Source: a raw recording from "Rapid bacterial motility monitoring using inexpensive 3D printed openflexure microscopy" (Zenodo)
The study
The authors developed a miniature soft-agar motility assay for antibiotic susceptibility. Pseudomonas aeruginosa or Escherichia coli (about 1e8 CFU/mL) were added to the open end of 200 µm microcapillaries filled with 0.4% Mueller-Hinton agar with gentamicin, ceftazidime or no antibiotic.

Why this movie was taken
One inlet per condition was filmed; this is unstained P. aeruginosa ATCC 10145 with gentamicin 4 µg/mL. The capillary runs diagonally, its inlet probably at the dark zone at upper right (inferred from the image). Top: bright field in grey. Bottom: the same field minus its median over time, band-pass filtered and amplified; moving cells are small dark or bright dots, depending on focus, and stationary things, including non-moving cells, vanish. Wall or debris outlines and field-wide grain changes come from drift or compression. The focal plane is thinner than the capillary. About 0.6-0.7 µm/pixel (inferred). 120 frames, each the mean of 2 camera frames, about 0.133 s apart, roughly 41.7 to 57.7 s into the file; timing is approximate. Time since bacteria were added and temperature are unknown; no stimulus is recorded in this excerpt, which was not chosen for its content.

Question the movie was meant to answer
Do bacteria move at the inlet with this gentamicin concentration and, if so, where and how?

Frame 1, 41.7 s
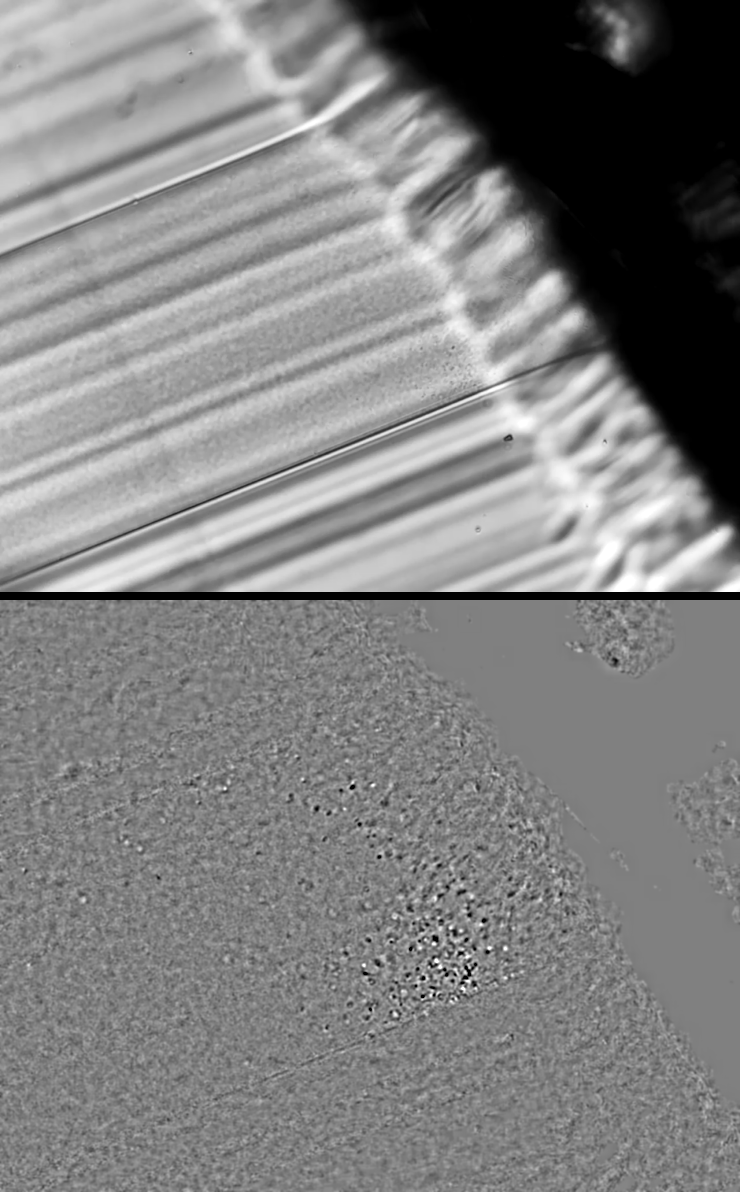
*Pseudomonas aeruginosa* is a rod about 1.5-3 µm long that swims with one polar flagellum, whose rotary motor runs on the proton-motive force across the inner membrane. In other work it alternates runs with reversals and pauses, and in agar softer than this it swims through water-filled pores with frequent trapping and escape [PMC13188907]. Here the cells meet a gel at the capillary mouth, with nutrients and gentamicin inside. Gentamicin binds the 30S ribosome and causes mistranslation. It is not known to block the flagellar motor directly, so any loss of swimming should follow drug uptake, probably through faulty membrane proteins and disturbed energetics. In *E. coli*, lethal aminoglycosides raise the membrane voltage rather than simply collapsing it [PMC7406350], so how soon motors would fail is hard to predict. The assay asks whether 4 µg/mL stops them.

At this moment many cells are away from any fixed position: they survive median subtraction as a dense crowd just inside the probable inlet, against one side wall. A thinner scatter of cells reaches toward the opposite wall, and only a few lie deeper in the lumen. The inlet population therefore probably includes motile cells, perhaps concentrated in a fluid pocket or looser gel along that wall. One frame cannot separate swimming from Brownian jiggling or flow, and immobile or out-of-focus cells would go uncounted.

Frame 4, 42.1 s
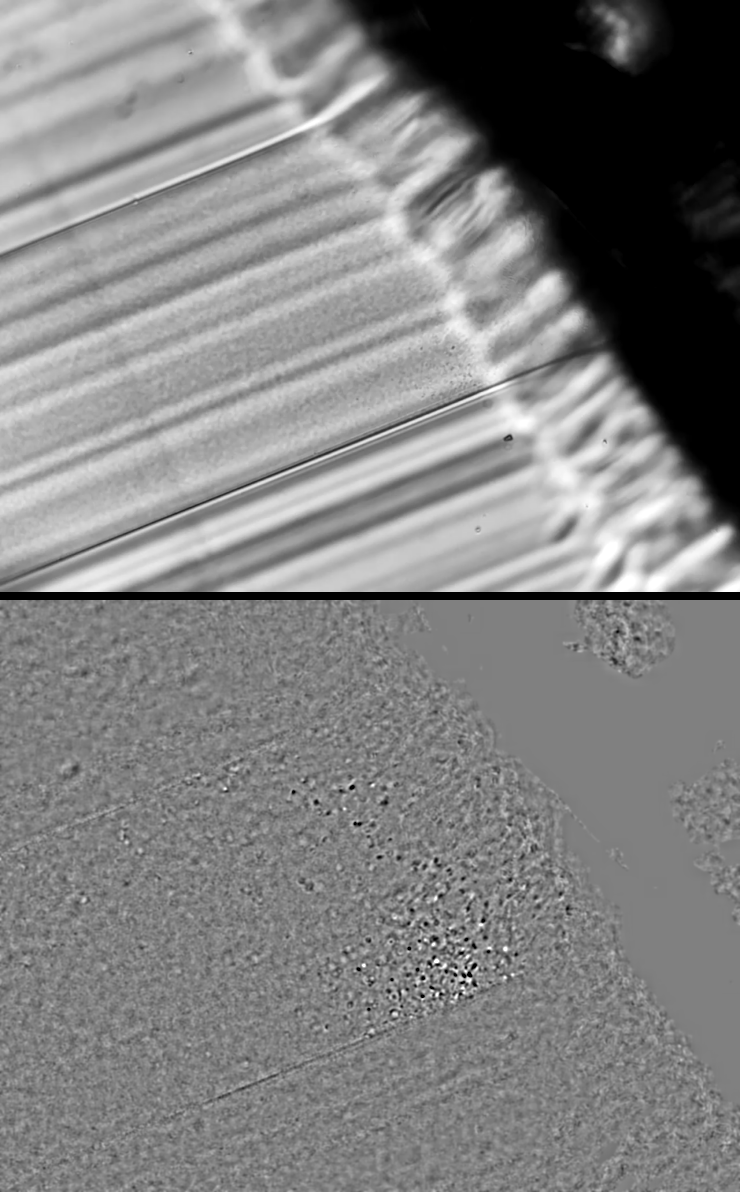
Most of the cells that can be followed barely travel over this 0.4 s. In the sparse group near the opposite wall, individual cells keep nearly the same arrangement, mostly shifting by no more than about 1-3 µm, and some not measurably. One of them slides about 4 µm toward the opposite wall while its neighbours stay put; diffusion would carry a rod less than 1 µm in that time, so slow active motion is possible. In the dense crowd neighbours rearrange slightly and flicker in contrast, but no cell clearly crosses it. *P. aeruginosa* swimming freely in liquid typically covers tens of µm per second, which would be roughly 8-20 µm here, so sustained fast runs are not evident among these cells.

The first note's lean toward motile cells should therefore be weakened: escaping a 16 s median needs only slow displacement. Brownian motion, slow flow or drift, and swimmers paused or caught in gel pores all remain possible, and the differing small shifts argue against one uniform flow. Gentamicin could have weakened the motors, but trapping in agar would look the same, and fast cells might be missed in the crowd or outside the focal plane.

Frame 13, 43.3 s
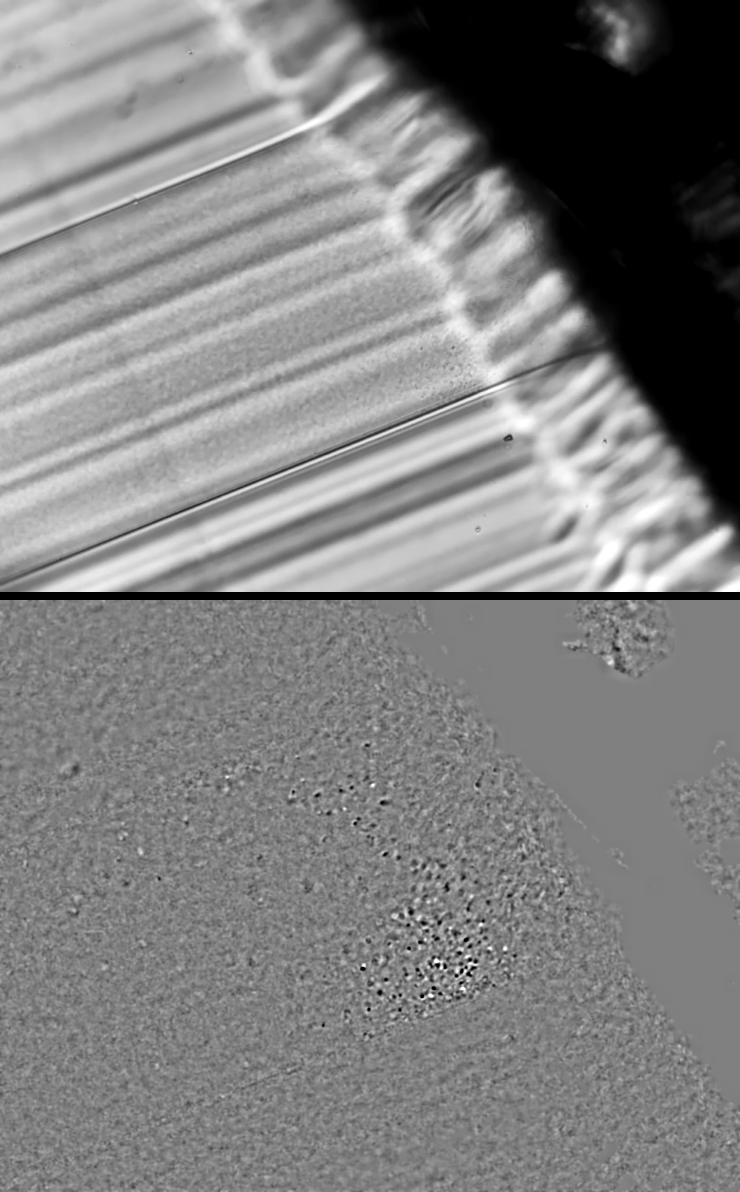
The inlet population stays largely in place for another 1.2 s, so most trackable cells are jiggling or held rather than swimming. Several cells in the sparse group near the opposite wall keep their positions to within about 1-2 µm. The cell that had begun to slide continues the same way for about 4-5 µm until 42.8 s, loses contrast on the way, and then stops. Its whole displacement, about 8 µm in 1.1 s, is several times what free diffusion would give, so a slow swim or an escape from one gel pore to the next is likely. In the crowd, recognisable cells stay put while neighbours shift slightly and change contrast, probably by tilting or moving in depth. Free diffusion alone would move a rod this size roughly 1 µm in this time, whereas typical swimming would carry it tens of µm.

One cell becomes visible beyond the sparse group near 43.0 s and remains there. No approach path is visible, so it may have risen into focus or swum in and stopped. With no shared displacement among the cells, sustained bulk flow now looks less likely. For most cells, Brownian motion with gel confinement is the simplest reading. Lost motor power from gentamicin remains possible, but an untreated comparison would be needed to separate it from trapping.

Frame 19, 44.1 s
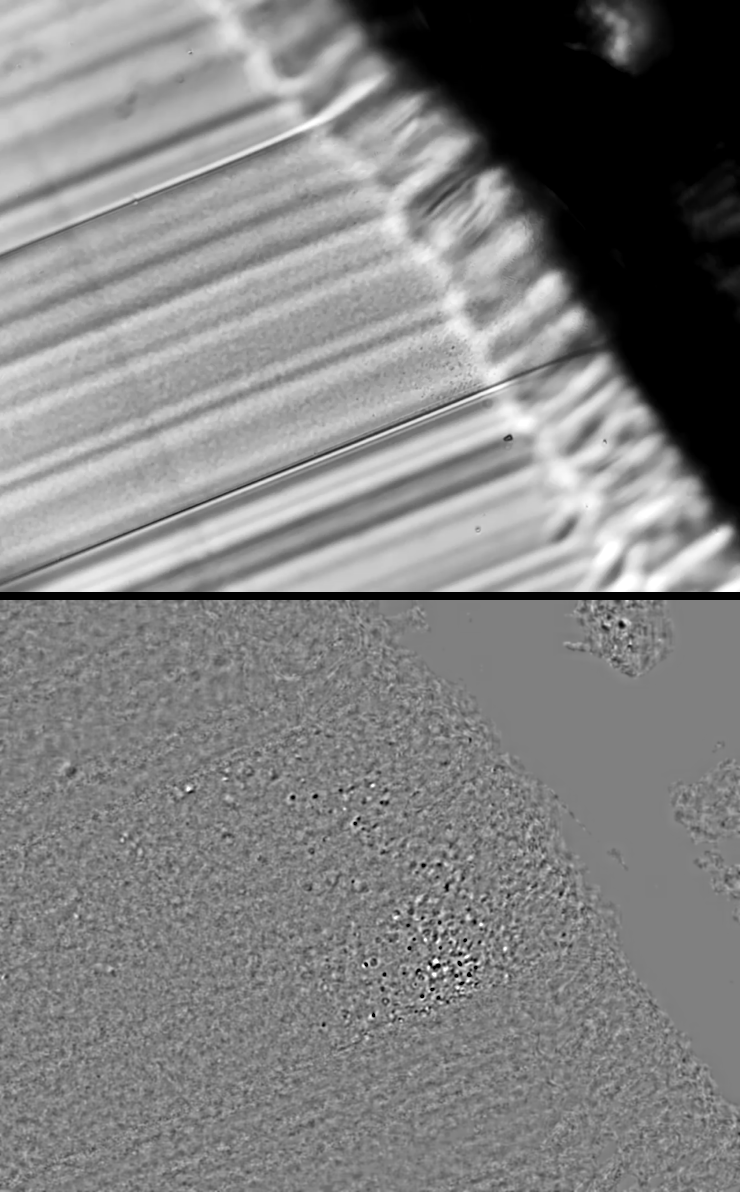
The inlet cells are held in place rather than swimming, and 0.8 s without a run that can be followed fits confined Brownian motion. Two cells at the inner edge of the sparse group, and an isolated one beyond the crowd near the side wall, stay within about 1 µm. Others in the crowd shift by only a few µm.

The main change is in contrast: part of the crowd fades by 44.1 s, and some cells become ring-like, as rods do when they move out of focus. The video picture is fully refreshed at 44.0 s and its grain changes everywhere at that moment, while the walls keep their place and sharpness. Much of the fading is therefore probably compression, not evidence that cells left or lost activity. A brighter spot near the opposite wall likewise has no visible approach path. Slow or stalled motors, gel trapping and effects of gentamicin remain indistinguishable here; lack of travel does not show that these cells are dead.

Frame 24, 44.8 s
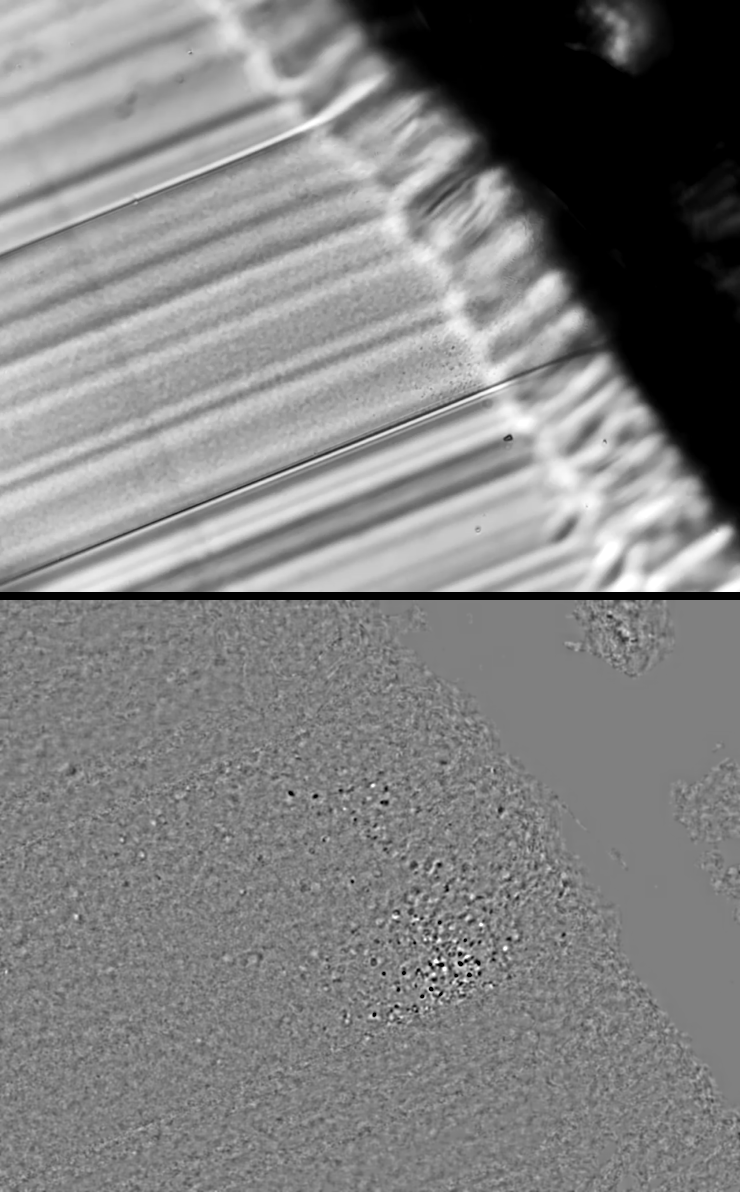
One cell on the crowd's inward side makes a short swim, the first clear hop of this kind. It keeps its place to within about 1 µm until 44.4 s, then travels about 8 µm deeper into the lumen by 44.8 s, at roughly 20 µm/s, in a track that can be followed from frame to frame. Diffusion would carry a rod about 1 µm in that time, and the cells around it do not follow, so flow is unlikely. A flagellum still turning and pushing the cell from one pore to another fits best. At least one motor therefore still works in the gentamicin gel.

Most other cells stay local. At the inner edge of the sparse group, the two steadiest cells stay within about 1 µm over 0.7 s, when typical free swimming would carry them roughly 15-35 µm. The crowd beside the side wall keeps its extent. Close to the steady cells, a closely spaced pair loses contrast between 44.3 and 44.5 s, and one dark cell remains within about 3 µm, so tilting or a small change of depth is more likely than departure.

The bright spot near the opposite wall also fades; lying along the wall outline, it may not be a cell. For cells that do not move, trapping and gentamicin remain unresolved.

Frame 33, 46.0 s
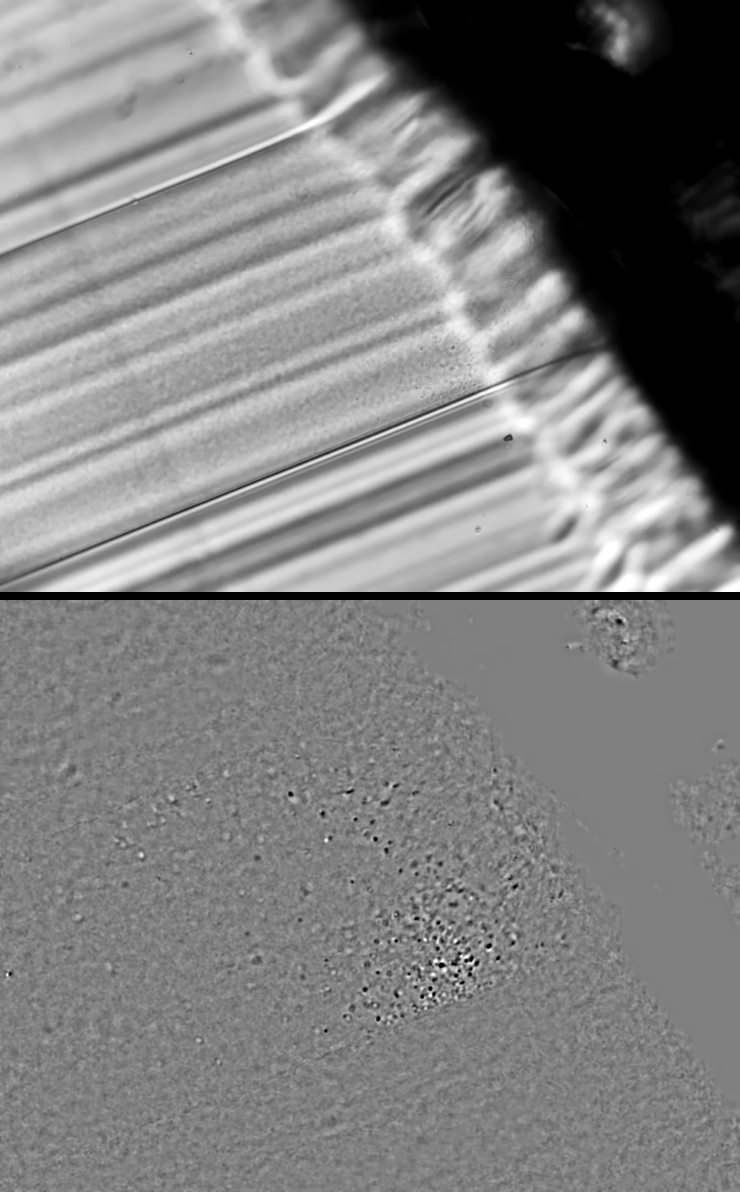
Several inlet cells now swim short distances while most stay local. In the sparse group near the opposite wall, the innermost cell stays within about 1 µm, but its previously steady neighbour leaves its place at about 45.6 s. It moves about 8 µm across the lumen toward the crowd's side by 46.0 s, at roughly 20 µm/s and still moving. Its positions link in every frame, so this is one cell escaping a gel pore or resuming a run, not a second cell entering focus.

On the crowd's inlet side two more cells travel in different directions at about 10-13 µm/s. One moves about 10 µm over the second before 46.0 s; the other covers about 12 µm from 45.1 s. Diffusion would give only 1-2 µm, and the differing directions while neighbours hold still argue against flow. These speeds are below the roughly 30 µm/s peak reported for *P. aeruginosa* in liquid, and in other work soft agar itself slows and shortens runs [PMC13188907].

Another cell deeper in the lumen reverses contrast almost in place, probably by passing through the focal plane, though the picture is refreshed at the same moment. The crowd makes no collective advance. Some motors clearly work at this gentamicin concentration, even if most cells are not travelling.

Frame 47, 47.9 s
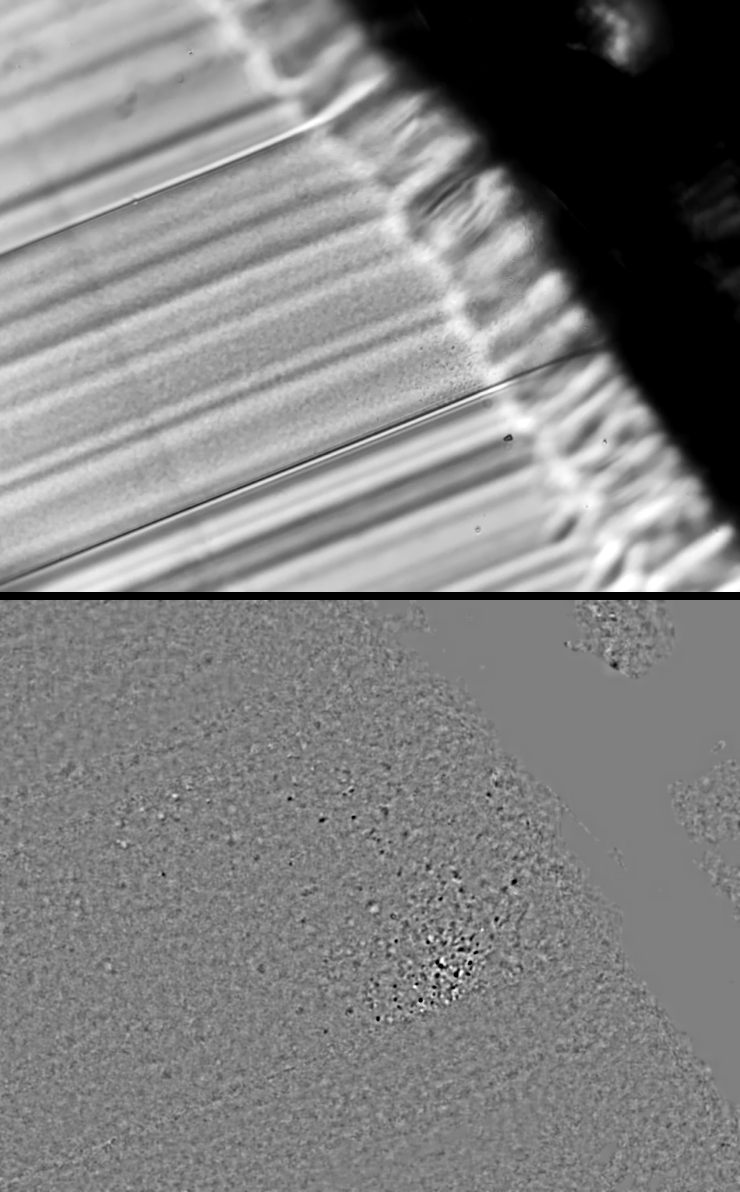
One inlet cell makes a sustained swim over these 1.9 s. It is one of the two that had begun to move on the crowd's inlet side. It turns, travels some 25 µm across the capillary toward the opposite wall at about 15 µm/s, and slows to about half that speed from 47.5 s. In the sparse group, the cell that had left its place continues about 9 µm to 46.4 s, then stops for some 0.4 s and fades; by 47.1 s a dark cell lies about 5 µm away. Run, pause and turn are what a single polar flagellum produces, and in other work gel pores interrupt runs in this way [PMC13188907].

A third, fainter cell probably leaves the crowd's edge at 47.1 s, crosses about 12 µm of the gap toward the sparse group by 47.8 s, and stops there. It appears to come from a blurred spot, so a rise into focus may contribute to its track.

Most other cells hold still or jostle. The innermost cell of the sparse group stays within about 2-3 µm, and a cell deeper than the group keeps its place to within about 1 µm until about 47.3 s, then fades, probably by leaving the focal plane. The moving cells take different directions, so the population is not being carried along. The crowd does not advance, and gentamicin and trapping remain possible reasons why most cells do not swim.

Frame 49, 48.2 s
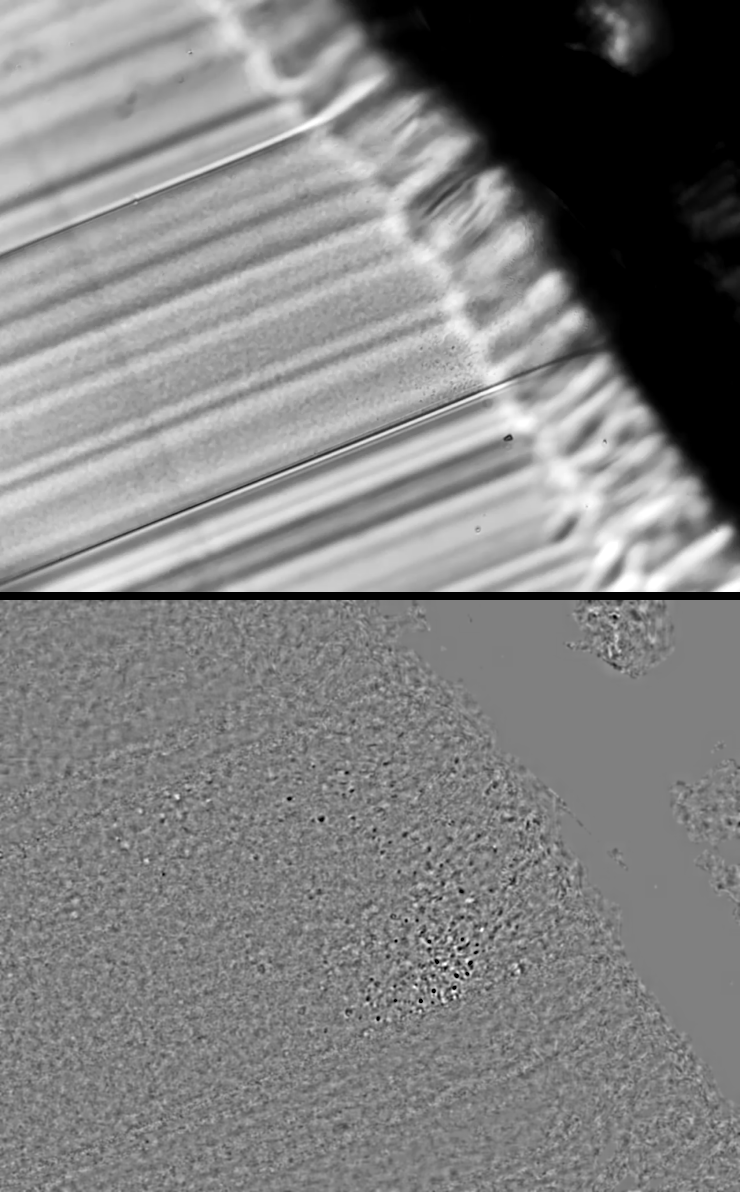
The cell swimming on the crowd's inlet side now turns and speeds up again, covering about 4 µm in 0.3 s toward the inlet and opposite wall. That is about 16 µm/s, far beyond the half micrometre expected from diffusion. It is the same cell as in the previous interval, so its motor has driven several runs separated by a slow turn.

Most other cells stay put. The two innermost cells of the sparse group, a single cell deeper in the lumen and several at the inward edge of the crowd hold position to within about 1 µm. This window is too short to show whether the gel confines them, since diffusion alone would move them little.

A conspicuous cell on the inlet side of the crowd loses contrast at 48.2 s but keeps its place, and a third sparse-group cell fades in place. A dark clump within the crowd breaks into separate dots, probably as overlapping rods tilt or change depth slightly. The video picture is refreshed at 48.0 s and its grain coarsens just after, so these contrast changes are not evidence that cells left.

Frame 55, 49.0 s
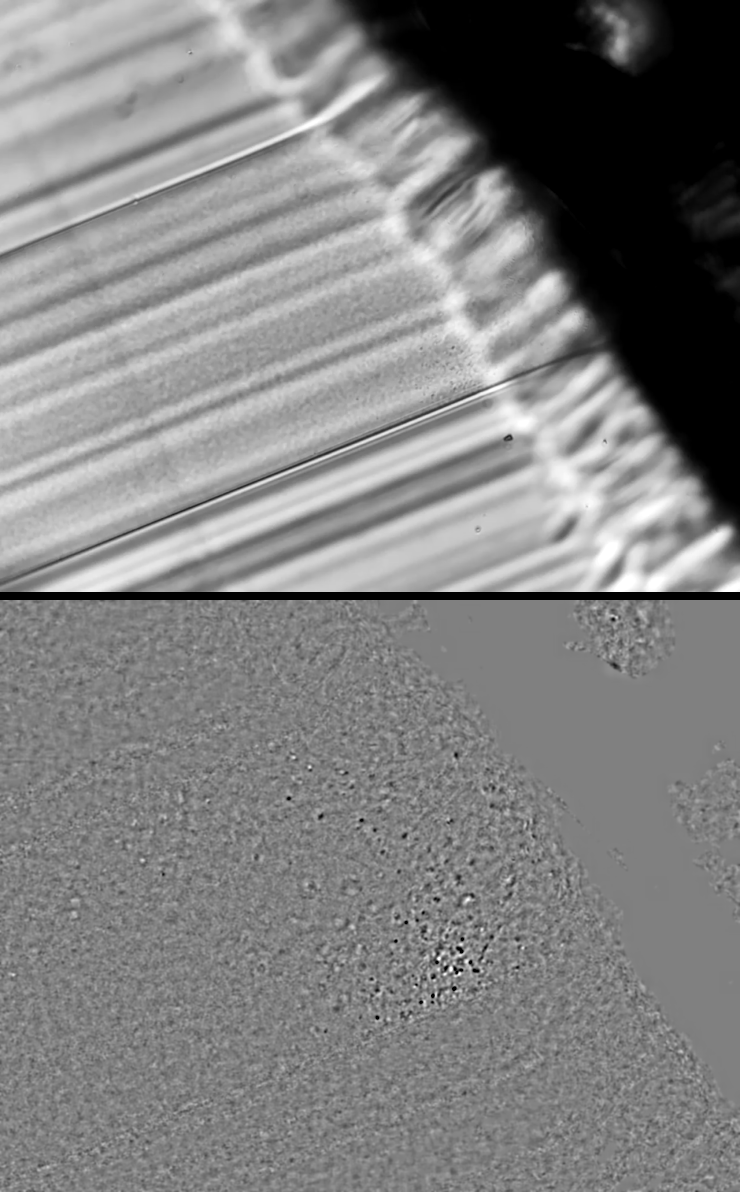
The swimmer on the crowd's inlet side keeps going, covering about 14 µm more in 0.8 s in a nearly straight line toward the inlet and the opposite wall. At about 18 µm/s this is flagellar propulsion: diffusion would give about a micrometre, and cells beside its path hold still. It can be traced through some 4 s and two turns, so at least one cell in the gentamicin gel swims persistently rather than in a single jerk.

Most other cells remain local. The innermost cell of the sparse group and a lone cell deeper in the lumen stay within about 1-2 µm. The innermost cell's neighbour also holds its place until 48.8 s and only begins to shift at 49.0 s.

In the sparse group, a third cell darkens around 48.7 s, and another, nearer the inlet, strengthens over the last few frames. Both emerge within a few µm of fainter spots already there, so they more likely came into focus than swam in. Some cells at the crowd's inward edge fade, and ring-like, probably defocused cells appear beside it. The walls keep their sharpness, so individual movement in depth or compression explains this better than a focus change.

The crowd does not advance. For the cells that stay put, slow motors, gel trapping and gentamicin remain indistinguishable.

